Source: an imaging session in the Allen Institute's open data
# Visual cortex behind an eye that will not hold still

This mouse's eye swung from side to side about once a second for 75 minutes. It swung in front of photographs, a film and a blank grey screen, while the animal mostly sat still. The movement looks like pendular nystagmus, an involuntary oscillation of gaze, and it was no planned part of the experiment.

The swing put each picture on a slightly different patch of retina every time it appeared, and deep excitatory neurons in primary visual cortex registered the difference. About a third of the cells that responded to a picture did so roughly four times more strongly when the eye pointed one way than the other. Yet the picture could still be read from the population on 95% of showings. Much of this account concerns that contrast between gaze-sensitive cells and a dependable population.

## The circuit and the experiment

Primary visual cortex receives the retinal image by way of the thalamus. Each neuron responds to a limited region of that image, its receptive field, which moves across the world whenever the eye moves. Local inhibitory cells limit how strongly and how long it fires, and the animal's state adjusts both.

The 186 neurons followed here lay in one plane 375 micrometres below the surface, probably near the border of layers 4 and 5. Layer 4 is the main recipient of thalamic input, and layer 5 sends output to the rest of the brain. The cells were excitatory and made the calcium indicator GCaMP6f, which brightens when a neuron fires. A two-photon microscope imaged them 31 times a second.

The mouse, a female aged six and a half months, had been trained to lick for water when a repeating picture changed. On this day the spout was withdrawn and she only watched, head fixed, on a freely turning wheel. The eight pictures were not her training set, but she had met them in nine earlier sessions. For an hour a picture appeared for a quarter of a second every three quarters of a second. It changed 354 times and was omitted 171 times. Five minutes of grey came before and after, and a short repeated film ended the session.

Responses below are percentage changes in a cell's fluorescence, after removing a steady ripple, probably instrumental, and the glow of the surrounding axons and dendrites, called neuropil. "Inferred activity" is an estimate of firing from the larger calcium transients, so it can exaggerate proportional changes. The neuropil brightened about 65 milliseconds after each picture appeared, as expected of a visual response. Results come from periods of stillness unless walking is mentioned.

## The eye oscillates, and pictures briefly speed it up

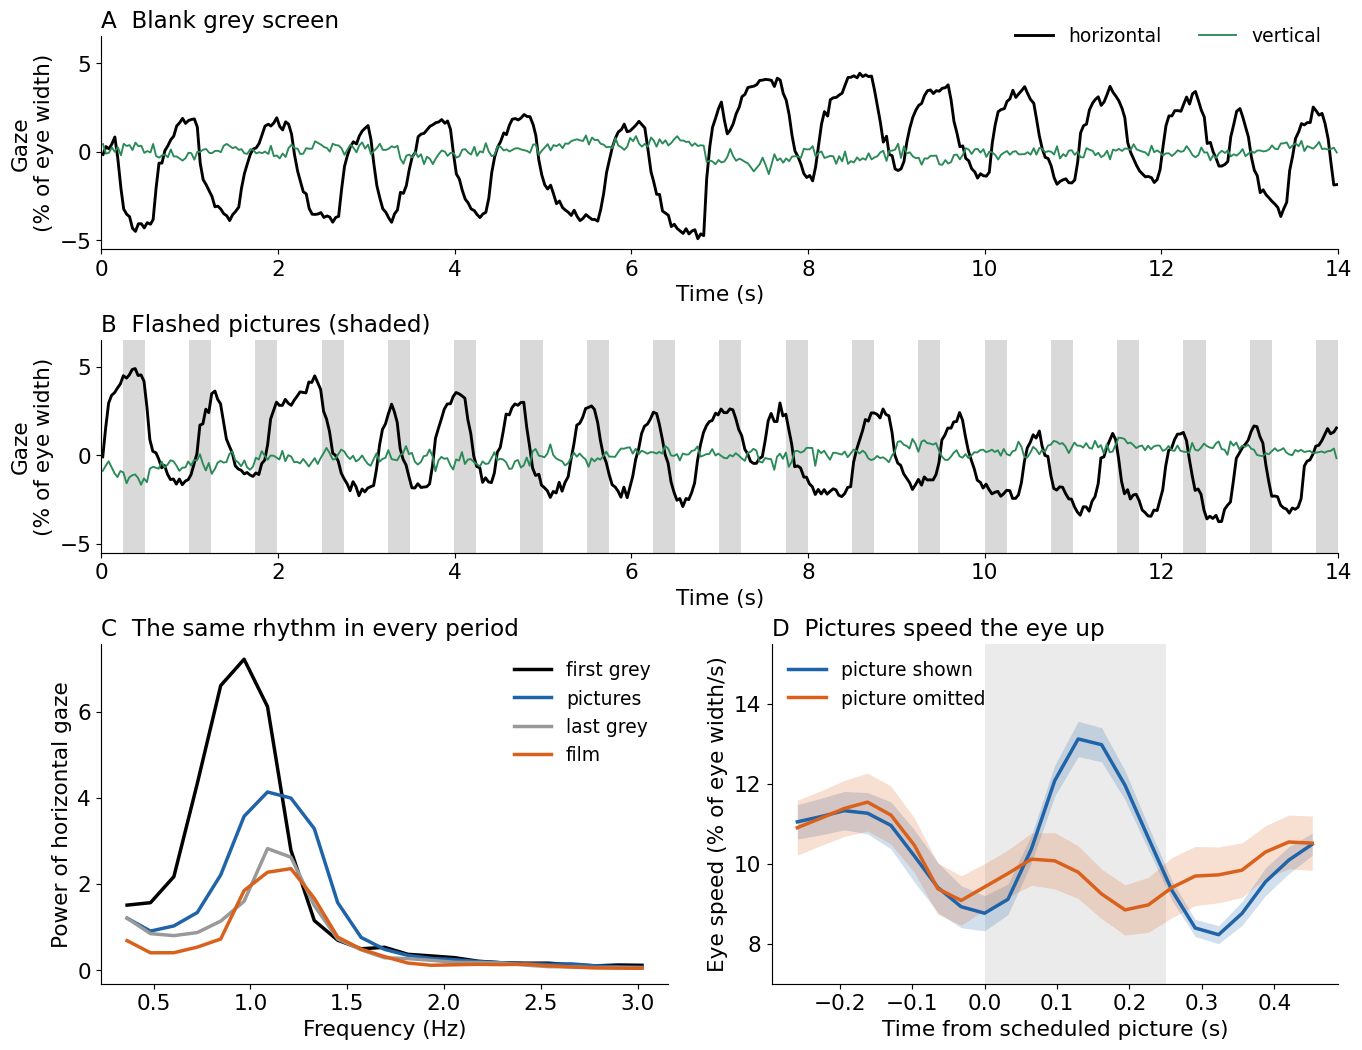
*Gaze on a blank screen (A) and during pictures (B), its rhythm in each part of the session (C), and eye speed with and without a picture (D). Bands and bars in all figures are standard errors.*

The oscillation was almost purely horizontal and was present for about 96% of the time that the eye could be tracked at rest. Across 4,310 cycles the median period was 0.84 seconds, and the median swing was 4.6% of the width of the eye opening. For typical mouse eye dimensions that is roughly 5 to 8 degrees, although gaze was not calibrated. Over the session the rhythm quickened from 1.0 to 1.2 cycles a second and shrank by a third. The pupil moved while the outline of the eye stayed nearly fixed, so a shaking head or camera does not explain it.

The pictures did not create the rhythm, since it was strongest before any had appeared. They did act on it. Between 0.1 and 0.2 seconds after a picture came on, the eye moved about 30% faster than on omissions that caught it at the same position and velocity. It then slowed, and travelled only about 5% further in all before the next picture. The pictures also pulled the rhythm weakly into step with them.

Normally, a pattern slipping across the retina triggers the optokinetic reflex, which reduces the slip, although brief flashes are a poor test of it. Horizontal pendular nystagmus is known in mutant mice. Animals lacking the aryl hydrocarbon receptor oscillate at 0.5 to 5 cycles a second and have a weak optokinetic reflex (PLoS One, 2013; PMC3536739). In a model of night blindness, rhythmic firing in the retina drives the eyes at about 5 cycles a second (PLoS Biology, 2019; PMC6741852). Neither mutation is listed for this mouse. My guess is an unstable gaze-holding loop that visual input nudges but fails to damp. One eye in one session cannot establish the cause.

## Where the eye points sets how strongly a cell responds

The pictures drove few cells strongly. Forty-five of the 186 (24%) responded reliably, by at least 1%, to some picture. Thirty-four of those reached that level for just one of the eight, and none for more than three.

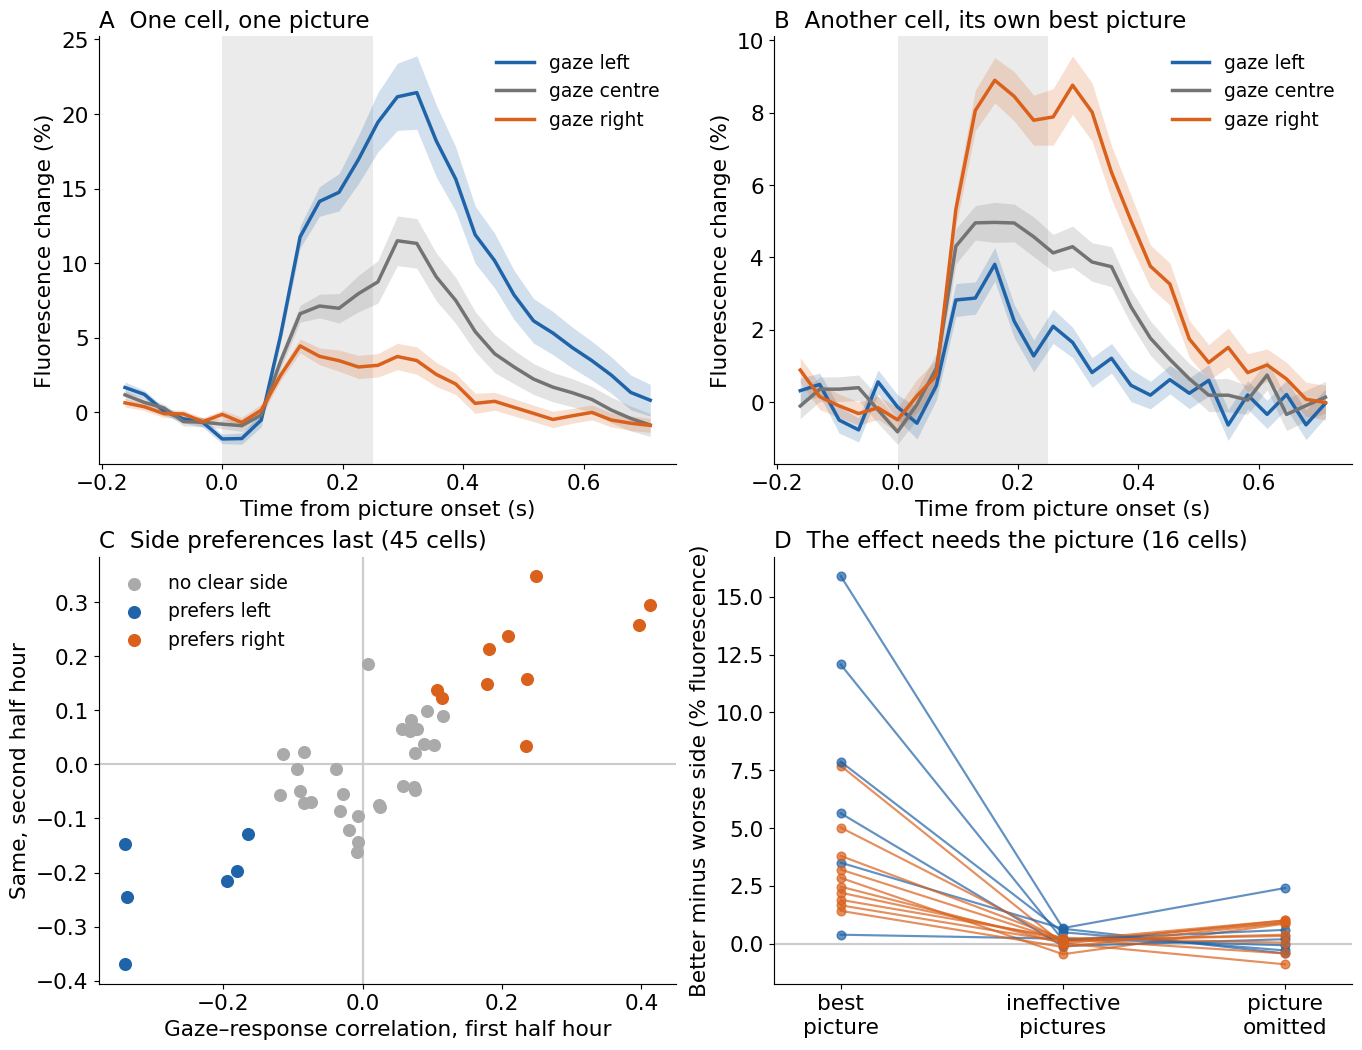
*Two strongly gaze-dependent cells (A, B), the consistency of side preference (C), and its dependence on an effective picture (D). Left and right refer to the eye camera's view.*

In 16 of the 45 cells, the response to the best picture depended on where the eye was pointing while that picture was up. Ten preferred rightward gaze and six leftward. These cells averaged 6.3% on their better side and 1.5% on their worse side, the two sides being the outer thirds of gaze positions, about one full swing apart. Across all 45 cells, with each cell's better side chosen from separate trials, the figures were 4.2% and 2.2%. Side preferences in the first half hour closely predicted those in the second (correlation 0.85).

Position mattered more than motion. Only two cells depended on the direction in which the eye was travelling, and four on its speed. Some cells responded well at every gaze position, including the strongest responder in the field.

The dependence appeared between showings of the same picture only seconds apart, so slow drift cannot explain it. It held after allowing for pupil size, brain movement and repetition. The surrounding neuropil showed only a tenth of the effect. Nor did gaze simply add activity: the gap between sides was 4.8 percentage points for the best picture, 0.2 for ineffective pictures and 0.4 for omissions.

The probable mechanism is geometric. At one end of the swing a suitable edge or texture falls inside a cell's receptive field, and at the other end it slides out. Different cells need different features, so they prefer different sides. A signal about eye position that multiplies visual responses could produce the same pattern, and the two cannot be separated here. A preprint on marmosets attributes most of the firing-rate variability in cortex serving the centre of gaze to small eye movements acting through the retinal image (bioRxiv; PMC13738441). In this mouse, gaze explained a modest part of the variability, with correlations of at most 0.36 on single showings.

Some cells followed the eye without any picture. During the opening grey period, 32 of the 186 rose and fell with the swing, typically by about 1%, although many were borderline. Far fewer did so in the closing grey period, when the swing was smaller, and the original 32 did not reliably keep their timing. They may have been seeing the edge of the lit screen, and are weak evidence for an internal copy of the eye movement.

## Picture preference survives both the swing and the hour

A simple weighted sum of the cells' signals identified which of the eight pictures was on the screen on 95% of showings it had not been trained on, against 12.5% by chance. Most showings were repeats, helped by lingering signal from the last one; on the first showing after a change, accuracy was 86%. It was similar for left, central and right gaze. The 45 picture-driven cells alone gave 91% overall. The remaining cells gave 67%, so weaker signals were widespread, although some could be leftover neuropil, which was itself informative (82%).

Gaze did exact a cost. A readout trained with the eye on one side scored 93% on that side and 87% on the other. Thirty-four of the 45 cells had the same best picture on both sides, compared with 41 between two interleaved samples of trials.

Preferences also lasted. Of 37 cells that were picture-driven in the first 20 minutes, 32 had the same best picture in the last 20. A readout carried between those periods slipped only from 92% to 89%. Responses did not fade with an hour of unrewarded viewing: the median cell's response grew by 29%. The pupil widened over the same time, but neither pupil nor gaze accounted for the growth, and a slow change of focus remains possible.

The population's tolerance probably comes from pooling. Gaze mostly changed how strongly a cell answered its picture, and less often which picture it answered. Cells that weakened on one side were offset by others that strengthened or did not care. Eight very different photographs are an easy test, however, and this says little about the mouse's fine vision.

## Repeated pictures hold a few busy cells down

Total inferred activity was about 30% lower during the pictures than on grey, but the drop was concentrated. Five cells that supplied a third of all activity on grey lost four fifths of it, and the rest together changed little. Across the field, 86 cells fell and 100 rose. The film, which came last, drew 2.4 times as much activity as the pictures.

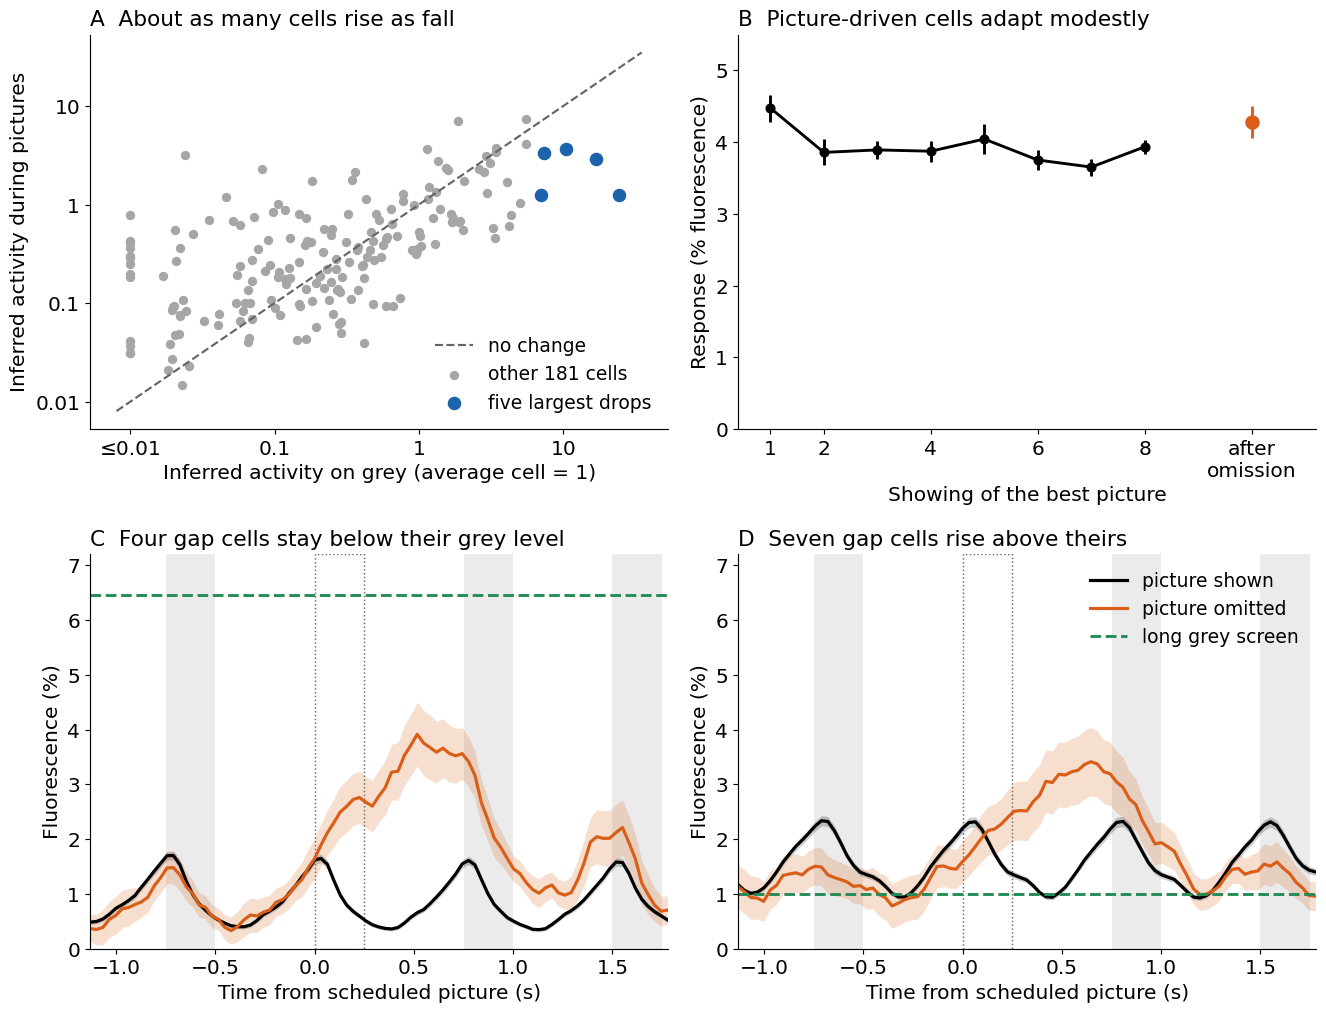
*Each cell's activity on grey and during pictures (A), adaptation to a repeated picture (B), and two kinds of cell that climb in the gaps between pictures (C, D). The dotted outline marks the omitted picture.*

Picture-driven cells adapted modestly. Allowing for the fading glow of the previous response, they answered the first showing of their best picture by 4.5%, the second by 3.9% and the fifth onward by 3.7%. Inferred activity fell more steeply, by about half. After an omission the same picture drew 4.3%, although only six cells in ten showed this recovery. Fast adaptation, perhaps through depression of input synapses, could explain the pattern without a dedicated change detector.

Eleven cells, only two of them picture-driven, ran largely in the opposite phase. They began to brighten about 0.2 seconds after a picture vanished, climbed through the gap, and fell within about 0.1 seconds of the next onset. When a picture was omitted they kept climbing, to 3.3%, compared with 1.1% when it was shown. Inferred activity across the whole field doubled after an omission.

Such ramps resemble anticipation. In the upper layers of mice doing this task, they are typical of VIP inhibitory neurons viewing familiar pictures and rare in excitatory cells (Garrett and colleagues, eLife, 2020; PMC7043888). Here they appeared in 6% of deep excitatory cells with no reward at stake.

Release from inhibition is the simpler reading for four of the eleven, all among the five busy cells. They averaged about 6% on a long grey screen and regained only 3.6% after an omission. The other seven averaged 1% on grey but reached 2.2% in a normal gap and 3.2% after an omission, so plain recovery cannot explain them. In nine of the eleven, gap activity depended on which picture had just been shown, as expected of a rebound from that picture. With only one picture rhythm, the session cannot exclude an expectation signal.

## Walking prolongs the cortical response

The mouse moved the wheel for only 8% of the session, in 45 bouts that typically lasted eight seconds and averaged 3 centimetres a second. Even this slow, halting walk raised inferred activity 4.6-fold. Seventy-seven cells became reliably more active and only four reliably less, although decreases are hard to detect in such quiet cells. A tenth of the cells supplied 65% of the increase, and the same cells were favoured early and late in the session (rank correlation 0.84). Activity also rose 3.7-fold during the 45 seconds of walking on grey, so pictures were not required.

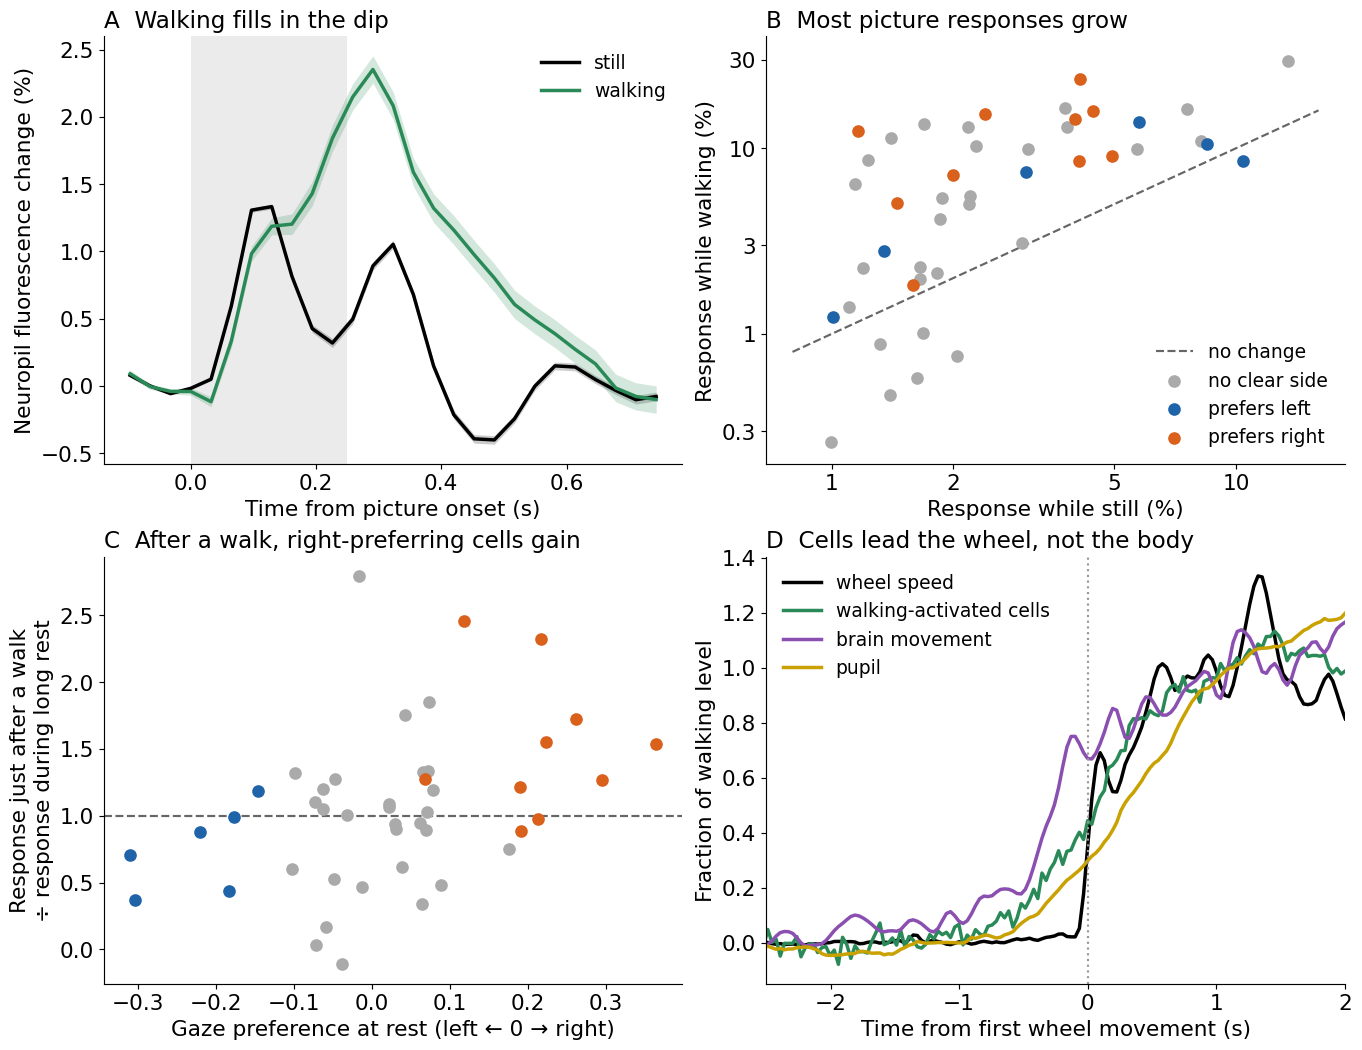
*Walking reshapes the neuropil response (A) and enlarges most cells' responses (B). Its after-effect follows each cell's gaze preference (C). Activity rises shortly before the wheel turns (D); brain movement stands in for body movement.*

The median picture-driven cell responded 2.2 times as strongly during walking. Twenty-six of the 45 more than doubled their response, while four weak responders lost more than half. Picture identification rose to 99%.

The neuropil shows when the extra activity arrived. At rest, a picture evoked a peak at about 0.12 seconds, a dip at 0.23 seconds while the picture was still on, and a second peak at 0.32 seconds. Walking left the first peak about the same, 1.2% against 1.3%. It abolished the dip, raising that point from 0.3% to 1.8%, and the response went on to a single large, late peak. The dip was reduced in all 33 bouts with enough pictures to judge. It was fully back in the 15 seconds after a walk, although the pupil was still enlarged, so it tracked movement more closely than pupil-linked arousal.

The two resting peaks are spaced like a 5-per-second rhythm, which familiar stimuli are known to evoke in mouse visual cortex (Journal of Neuroscience, 2021; PMC8018737). The second peak may also contain a response to the picture's disappearance. My interpretation is that the initial thalamic volley is similar in both states, and that walking weakens the inhibition that normally cuts it short. Inhibitory cells were not recorded, and other work shows that their response to locomotion depends on visual context (eLife, 2016; PMC5030095).

## Part of the walking effect comes through the eye

Walking also moved the centre of the eye's swing. In 37 of 41 measurable bouts gaze ended up further right, typically by nearly one full swing, and it then drifted back over tens of seconds.

That shift predicts which cells should benefit most, and the prediction held. Walking multiplied responses by a median of 3.6 in the ten cells that preferred rightward gaze, and by 1.7 in the six that preferred leftward gaze. Across all 45 cells, gaze preference measured during long rests predicted the walking gain (rank correlation 0.49), and still did after allowing for pupil size.

The 15 seconds after a walk separate the two influences. The general boost had gone, with the median cell back at 1.03 times its resting response, but gaze was still displaced. Right-preferring cells remained at 1.4 times their resting response, while left-preferring cells dropped to 0.8.

Walking therefore seems to do two things. It amplifies responses broadly, even in cells whose preferred side the eye has just left. It also changes what each receptive field is looking at. Some of what looks like a cell's individual sensitivity to locomotion is probably this change of view.

## Cells lead the wheel, but probably not the body

Before 40 walks that began from rest, the walking-activated cells started to brighten about 0.45 seconds ahead of the first wheel movement. The pupil began to widen about 0.3 seconds ahead. The cells showed no reliable build-up one to two seconds beforehand. Picture changes did not prompt the walks: 3 of the 31 that started during the picture hour came within 1.5 seconds of a change, where chance predicts between four and five.

The lead could be taken for a movement plan reaching visual cortex. But the brain had begun to shift under the microscope at least as early as the cells brightened, and the eye sped up in the same half second. The mouse was probably adjusting her posture before the wheel turned. The early activity most likely belongs to a general transition into movement, carried by neuromodulators, motor-related input and a shifting retinal image. Nothing here shows these cells anticipating the body.

## How far this reaches

These measurements come from one plane in one mouse with an abnormal eye movement, so the fractions should not be taken as norms for deep visual cortex. The dependence on gaze is the best-supported cortical result, and the explanations involving inhibition are hypotheses. In this animal, neither an unchanged screen nor a stationary wheel meant that a neuron was receiving the same input twice.

